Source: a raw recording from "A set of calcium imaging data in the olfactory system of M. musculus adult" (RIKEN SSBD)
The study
Two-photon GCaMP imaging in living adult mice, at several stages of the olfactory system, compares activity during nasal airflow (natural breathing, artificial sniffing or continuous flow) and during odors at several dilutions.

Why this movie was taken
It is one trial of a series with guaiacol 1:1000 or acetophenone 1:100, under periodic or continuous airflow. Here it is acetophenone 1:100 with continuous airflow; the odor itself may be pulsed. Odor, dilution and airflow are read from file labels. The target is mitral/tufted cells in the olfactory bulb, probably dendrites in glomeruli (inferred); GCaMP variant not recorded. Both panels show the same 509 x 24 µm strip (0.66 µm per displayed pixel). Top, gray: fluorescence, brighter with more calcium. Bottom: dF/F against the 47-52 s mean, blurred; black no change, red +30%, yellow +80%, white +150% or more, blue -25%, cyan -50%. The 207 frames, 0.106 s apart (each the mean of 3 scans), cover 47.0-68.8 s of a 76 s recording. Odor onset, about 54 s, is inferred, not recorded. There is no motion or bleaching correction, so drift can mimic signal change. The trial was not chosen for its content.

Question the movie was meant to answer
Does fluorescence change along the strip around odor delivery in continuous airflow, and if so where, when and in which direction?

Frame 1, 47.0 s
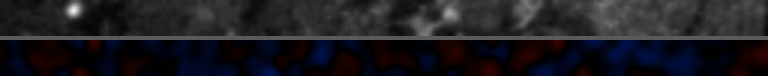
The strip most likely crosses the glomerular layer of the olfactory bulb, where mitral and tufted cells send dendritic tufts into glomeruli. In each glomerulus, axons from sensory neurons sharing one odorant receptor release glutamate onto these tufts, while periglomerular and short-axon cells restrain them and their neighbours. Depolarised dendrites admit calcium, which GCaMP reports as brighter fluorescence, over tenths of a second and so more slowly than spikes.

Sensory neurons respond to air pressure as well as odor, so breathing normally imposes a rhythm on the bulb. Continuous airflow should weaken that rhythm, letting the experiment ask which tufts acetophenone excites, which it suppresses, and whether the response lasts or adapts.

For now the dendrites appear to be at rest, about 7 s before the inferred odor onset. Calcium departs from baseline only in faint, scattered patches of both signs, with no glomerulus-sized area active, which fits noise and weak spontaneous activity. The compact bright body near one end, the brighter cluster at mid-strip and the diffuse neuropil beyond it probably differ in GCaMP content or resting calcium; brightness alone does not show that they are firing.

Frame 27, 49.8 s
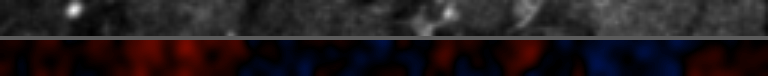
The dendrites remain in their resting state, still about 4 s before the inferred odor onset, but their calcium is not entirely still. It wavers by about 5-12%, sometimes together across patches 60-90 µm wide, roughly the size of a mouse glomerulus. The far neuropil, beyond the mid-strip cluster, dipped by about 10% near 47.4 s, rebounded to about 12% above baseline at 47.7 s and settled by 48.0 s. A patch beyond the compact bright body was about 7% low at 48.8 s and is about 7% raised now, while the far neuropil stays slightly low.

Tufts in one glomerulus share receptor input and are coupled to each other, so weak spontaneous input could move them together. Resting glomerular calcium in awake mice depends partly on spontaneous and airflow-driven spiking of sensory neurons (PMC13116878). In companion trials of this strip with an artificial sniff every 0.6 s, most resting tufts swing clearly at that period; here no such rhythm stands out, so continuous airflow has largely removed the sniff-locked drive. None of these swings is sustained, so they set the background that an odor response must exceed.

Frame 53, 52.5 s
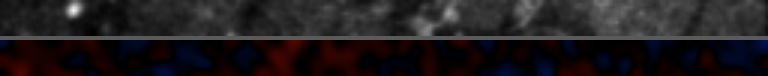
The dendrites remain at rest. At 52.5 s, about 1.5 s before the inferred odor onset and just outside the window used as baseline, calcium is close to zero change along the whole strip, so no drift has built up and no response has begun.

In between, the weak waver continued. The tufts beyond the compact bright body lost their modest rise by 50.2 s, dipped by about 6% near 51.6 s and were slightly raised by 51.8 s. The far neuropil rose by about 8% over some 70 µm at 51.1-51.3 s, was about 6% low at 51.8 s, then weakly raised again at 52.1 s. These regions did not keep step, so a single breathing rhythm shared by all glomeruli is unlikely; separate spontaneous input to each, plus noise, is more probable.

At 52.1 s the bright body in the mid-strip cluster and the streak beyond it dipped together by about 10-15%, then recovered by 52.5 s. They kept their lateral position to within about 0.2 µm and have wavered together through much of the rest period, so shared weak input or brief inhibition is likelier than sideways motion; a small axial movement is not excluded.

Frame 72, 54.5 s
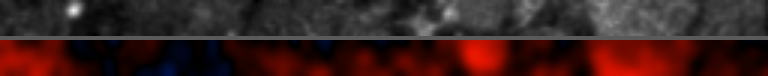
Acetophenone has probably reached the nose, and several groups of tufts are now excited together. At 54.5 s calcium is up about 25-30% in a patch roughly 27 µm wide just beyond the mid-strip cluster, about 18% (up to 23%) across some 70 µm of far neuropil, and nearly as much at the end before the compact bright body; the tufts just before the cluster begin to rise by about 6%. The far neuropil was still about 10% below baseline at 54.2-54.3 s, so it reversed within 0.2-0.3 s. Its dips at 52.9-53.1 and 54.0-54.3 s, with recovery between, look like the earlier waver rather than clear inhibition.

The shared timing, near the inferred onset, suggests a common sensory trigger: receptor axons probably release glutamate that depolarises these tufts. A pressure pulse from valve switching could do the same. The compact body and the tufts beyond it stay near baseline, which fits receptor-specific input and, with landmarks in place, argues against motion. Whether the response lasts is not yet known.

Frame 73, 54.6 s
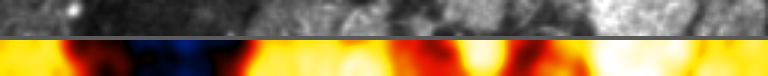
The tufts are now strongly and almost simultaneously excited, far beyond the earlier waver. Within about 0.1 s, calcium rises from about 25-30% to at least 150% above baseline in the far neuropil. It also climbs to about 80% or more in the patch beyond the mid-strip cluster, at both ends of the strip, and across about 95 µm just before the cluster. Such a steep rise probably reflects a synchronous volley of receptor glutamate, amplified by dendritic spiking and coupling between tufts.

Recruitment stops abruptly: about 115 µm beyond the compact bright body stays near baseline or slightly below, much as before, so inhibition is not shown. These borders probably separate glomeruli with different receptor input. The weaker bands flanking the mid-strip patch, with dark rounded gaps, may be interglomerular tissue containing unlabelled cells.

The silent stretch and fixed landmarks rule out a strip-wide brightness change and make motion unlikely. Acetophenone is the likely trigger, but a pressure transient at valve opening remains possible.

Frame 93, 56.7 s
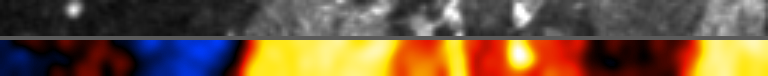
The glomeruli now go different ways, although most were recruited together. Tufts before the compact bright body peak near 110%, halve by 55.5 s and reach baseline by 56.4 s; those in the far neuropil stay near 140-150% until about 55.0 s and come within about 6% of baseline by 56.7 s; the mid-strip patch fades more slowly, to about 30%. Receptor adaptation, depressed glutamate release or growing inhibition could explain this.

The tufts just before the cluster and at the far end instead burst together every 0.6 s, with peaks at 54.7, 55.4, 56.0 and 56.6 s and troughs of about 20-55% between. No such rhythm stood out before odor, so odor pulses probably drive it, more than breathing. A juxtaglomerular or tufted cell in the band beyond the mid-strip patch responds weakly at first, then builds from about 65% to 115% over four bursts, peaking about 0.1 s after the tufts.

The unrecruited stretch has stayed about 12-15% below baseline since 55.1 s, up to 20% locally, across some 50 µm. Lasting beyond the waver, with landmarks fixed, this favors suppression. Periglomerular or short-axon inhibition could cause it, but in other work suppressed mitral/tufted dendrites nearly always showed reduced glutamate input as well (PMC8059884).

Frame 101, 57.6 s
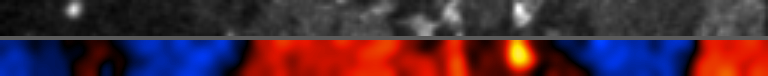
The tufts just before the mid-strip cluster and at the far end go through another shared cycle. Just before the cluster, calcium dips to about 37% above baseline at 56.9 s, rebounds to about 120% at 57.2 s (about 140% at the far end), then drops to about 27% by 57.6 s. This is one more turn of the 0.6 s rhythm, and the last drop is an ordinary trough, slightly deeper than those before it; only the tufts before the cluster have lost a little peak height, from about 137%. A common pulsed drive, most likely odor pulses, remains the simplest explanation.

The compact juxtaglomerular cell follows the cycle about 0.1 s later but keeps more calcium, about 70% at the trough, and its peaks still grow. A soma that clears calcium more slowly than thin dendrites would accumulate it from burst to burst in this way.

The far neuropil, so strongly excited at onset, goes below baseline from 56.8 s and reaches about -17% by 57.5 s, while its neighbours stay raised. Excitation has become an undershoot, through waning receptor input, lateral or intraglomerular inhibition, or afterhyperpolarization. The unrecruited stretch stays about 15% low, strengthening the case for sustained suppression.

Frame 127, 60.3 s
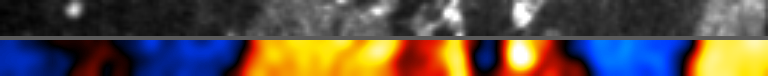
The active tufts are still being driven, and the drop at 57.6 s was only one trough. Both groups complete five more bursts, with peaks at 57.8, 58.4, 59.0, 59.6 and 60.2 s; at 60.3 s they are already falling. Just before the cluster, peaks slip from about 117% to 100% and troughs deepen to about 12-18%, while the far end keeps reaching about 140%, so adaptation is modest in one group and slight in the other. The ten intervals since onset average 0.61 s, too regular for free breathing and absent before odor, so pulsed odor delivery is the likeliest pacemaker.

The compact juxtaglomerular cell keeps about 85% at 59.4 s, when the tufts before the cluster nearly empty, and never falls below about 68%, again fitting slower clearance in a soma.

The far neuropil instead sinks further, to about -31% by 59.4 s, with only a small ripple in step with its bursting neighbours, which out-of-focus light could produce. The small patch beyond the cluster, excited at onset, reaches baseline by 58.2 s and ends slightly below. Waning receptor input or sustained inhibition could remove the spontaneous activity that maintained their resting calcium. In other work, mitral/tufted suppression was usually matched by reduced glutamate input (PMC8059884), which favors the former.

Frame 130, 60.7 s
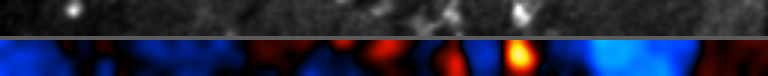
The two rhythmic groups of tufts lose their calcium together, as if their shared drive had paused. Just before the mid-strip cluster, calcium falls from about 75% above baseline to roughly zero within 0.4 s; at the far end it falls from about 100% to 5%, at least nearly halving each 0.1 s. A drop that is steepest first fits receptor glutamate release stopping in both glomeruli at once, then thin dendrites extruding calcium quickly. After earlier troughs the next upstroke began within about 0.1-0.2 s, but calcium is still falling now. This trough is deeper than those at 57.6 and 59.4 s, though whether odor input is ending remains open.

The compact juxtaglomerular cell falls too, from about 130% to 80% on average, and small bright bodies and processes around the cluster keep about 30%. Thicker structures thus clear calcium more slowly, as suggested earlier.

The far neuropil stays near -35% while its neighbours empty, so its suppression outlasts each burst.

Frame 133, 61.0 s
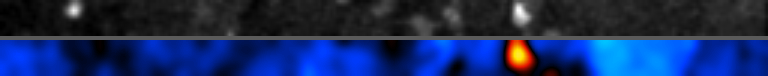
The rhythmic tufts have probably lost their drive altogether. Counting 0.6 s from the 60.2 s peak, a burst was due near 60.8 s, but none comes. Instead, calcium slides below baseline in both groups, to about -19% just before the mid-strip cluster and about -15% at the far end. The missing burst now favors the end of odor input, though one skipped cycle would look the same.

Going below baseline takes more than calcium clearance: afterhyperpolarization, inhibition outlasting excitation, or receptor axons too depleted or adapted to supply resting input could each explain it. Decreases now cover most of the strip, but the compact bright body and the band beside it fall only about 5%, so a general loss of brightness can explain little of them.

The bodies around the cluster lose their remaining 30%, while the juxtaglomerular cell still averages about 55%, with a brighter core, extending its slow clearance. The far neuropil stays near -36%, with no rebound yet.

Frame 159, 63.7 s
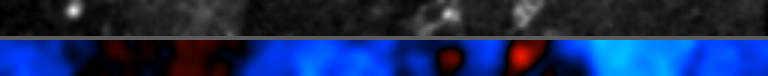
The odor-driven input has almost certainly ended. No burst appears in either rhythmic group through five further 0.6 s cycles, so one skipped cycle no longer explains the silence. In a companion acetophenone trial with periodic airflow, the same tufts go on bursting every 0.6 s at this stage, so what stopped here was the odor pulsing, with no airflow rhythm left to replace it. The tufts settle further below baseline, about -27% just before the mid-strip cluster and -25% at the far end, while the far neuropil stays near -40%. Lasting inhibition, afterhyperpolarization or reduced receptor input remain possible.

The juxtaglomerular cell's calcium keeps falling slowly, from about 55% to 20%. As it dims, the diagonal streak seen there before odor shows again.

The unrecruited stretch recovers by 61.9 s, then hovers around or just below baseline, as if its suppression were lifting. At nearly the same moment a body in the cluster climbs from about 20% below baseline to slightly above it, which probably also reflects released inhibition or returning resting input. The structures keep their pre-odor pattern, which argues against a large focal shift, though a slight one could still contribute.

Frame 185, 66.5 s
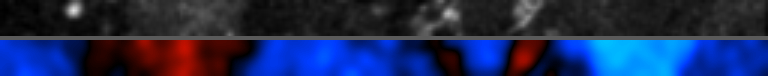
The tufts that acetophenone did not recruit now carry the clearest fresh activity, while those it excited stay depressed. Beyond the compact bright body, calcium sits near baseline at 64.1-64.7 s, hovers about 2-6% above it from 64.8 s, then jumps to about 13% (locally 23%) at 66.5 s across roughly 70-100 µm. This nearly matches the stretch that stayed silent at onset, so these tufts probably share input. The jump exceeds any pre-odor swing of this stretch, about 7%, but so far it is a single moment; rebound from suppression and returning spontaneous drive both fit.

The tufts before the cluster remain about 23-27% below baseline and the far neuropil near -40%, some 6 s after the last burst, while the far end has begun to recover, from about -26% to -17%. Bleaching or a general focus change fits poorly: a repeat acetophenone trial of this strip starts from nearly the same brightness and ends at nearly the same depression, and in a guaiacol trial, which hardly excited the tufts before the cluster, those tufts end above baseline. Reduced receptor input or prolonged inhibition is therefore likelier.

The juxtaglomerular cell falls from about 20% to 10% by 65.5 s, close to complete clearance.

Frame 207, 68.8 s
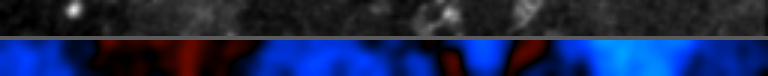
The tufts that acetophenone did not recruit have returned to weak wavering around baseline. Calcium beyond the compact bright body falls from about 13% to 3% by 66.9 s, slips slightly below baseline at 67.6 s and ends near 5%. Its swings have the size of the pre-odor waver, around a mean only about 4% above baseline, so a strong sustained rebound is unlikely. They do suggest that the suppression during odor has lifted.

The excited tufts recover only partly and unequally. More than 8 s after the last burst, calcium is about 21% low just before the mid-strip cluster, 13% low at the far end, and 31-35% low in the far neuropil, which has climbed from -40%. The mid-strip patch and the tufts before the compact bright body do not recover, at about -24% and -20%. In other work, glomerular responses lessened by a longer, 30 s odor exposure took minutes to recover, largely because of reduced peripheral input (PMC4585128). That fits reduced receptor input here; prolonged inhibition remains possible.

The juxtaglomerular cell levels off around 10%, so its slow clearance is essentially over. It and a cluster body brighten briefly together at 68.4 s, as they often did before odor, which could be shared input or slight focal movement.

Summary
Mitral and tufted dendrites, probably in several glomeruli, receive glutamate from receptor-specific sensory axons while local interneurons restrain them; GCaMP reports the resulting calcium. From 47 to 54 s the tufts rested with weak, uncoordinated wavering and no clear 0.6 s rhythm. Around 54.5 s several groups began to rise together, and by 54.6-54.7 s the far neuropil was near 150% above baseline. One stretch, beyond the compact bright body, was not recruited and stayed about 12-18% below baseline from 55.1 s until about 60.5 s.

The excited groups then diverged. The tufts before the compact bright body reached baseline by 56.4 s and the far neuropil by 56.8 s; the far neuropil was about 31% below by 59.4 s. Tufts before the mid-strip cluster and at the far end instead produced ten bursts together, 0.61 s apart, from 54.7 to 60.2 s, then emptied by 60.7 s. A juxtaglomerular cell built up calcium over the first bursts and cleared it over several seconds afterwards. Through 68.8 s the unrecruited stretch returned to wavering near baseline, while the formerly excited tufts stayed 13-35% low, some of them slowly recovering. Receptor adaptation, inhibition and afterhyperpolarization remain candidate causes.

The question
The movie answers where, when and in which direction, but not the cause. Fluorescence rises from 54.5 s, near the inferred odor onset, over most of the strip except the stretch beyond the compact bright body. By 57.6 s the tufts before the cluster, those at the far end and the juxtaglomerular cell are raised, while the unrecruited stretch and far neuropil are below baseline. At 61.0 s nearly everything but the juxtaglomerular cell is low; at 68.8 s the unrecruited stretch is near baseline. A second acetophenone trial of the same strip repeats this sequence closely. A guaiacol trial under the same airflow raises the tufts before the cluster only about 30% and briefly, so a pressure transient alone does not explain their response. Most other groups also jump at guaiacol onset, so a pressure contribution to the first burst is not excluded without a clean-air control.

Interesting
1. The most strongly excited neuropil at onset became the most suppressed, while its neighbours kept bursting. Strong early input may adapt or deplete receptor axons, or recruit inhibition. The reversal is certain in this trial and its repeat; the mechanism is not, although reduced glutamate usually accompanies mitral/tufted suppression in other work (PMC8059884). Imaging glutamate or receptor axons in the same glomeruli, with and without GABA receptor block, would separate these.

2. Two separated groups of tufts burst in step every 0.61 s, while the far neuropil between them rippled only slightly. The rhythm is absent before odor and ends with it, whereas under periodic airflow it is present before odor and continues afterwards. Pulsed odor is therefore the likeliest driver here. The synchrony and period are certain, the driver fairly so. Recording respiration and valve signals, then changing pulse rate, would identify it.

3. Depression lasted more than 8 s after the last burst in the tufts that had been excited, but not in the unrecruited stretch. It could be activity-dependent loss of resting input or prolonged inhibition. Confidence that it is biological is fairly high: the repeat trial starts again from nearly the same brightness, and after guaiacol the tufts before the cluster end slightly above baseline. Clean-air controls, longer recordings and a calcium-insensitive reference fluorophore would test it.

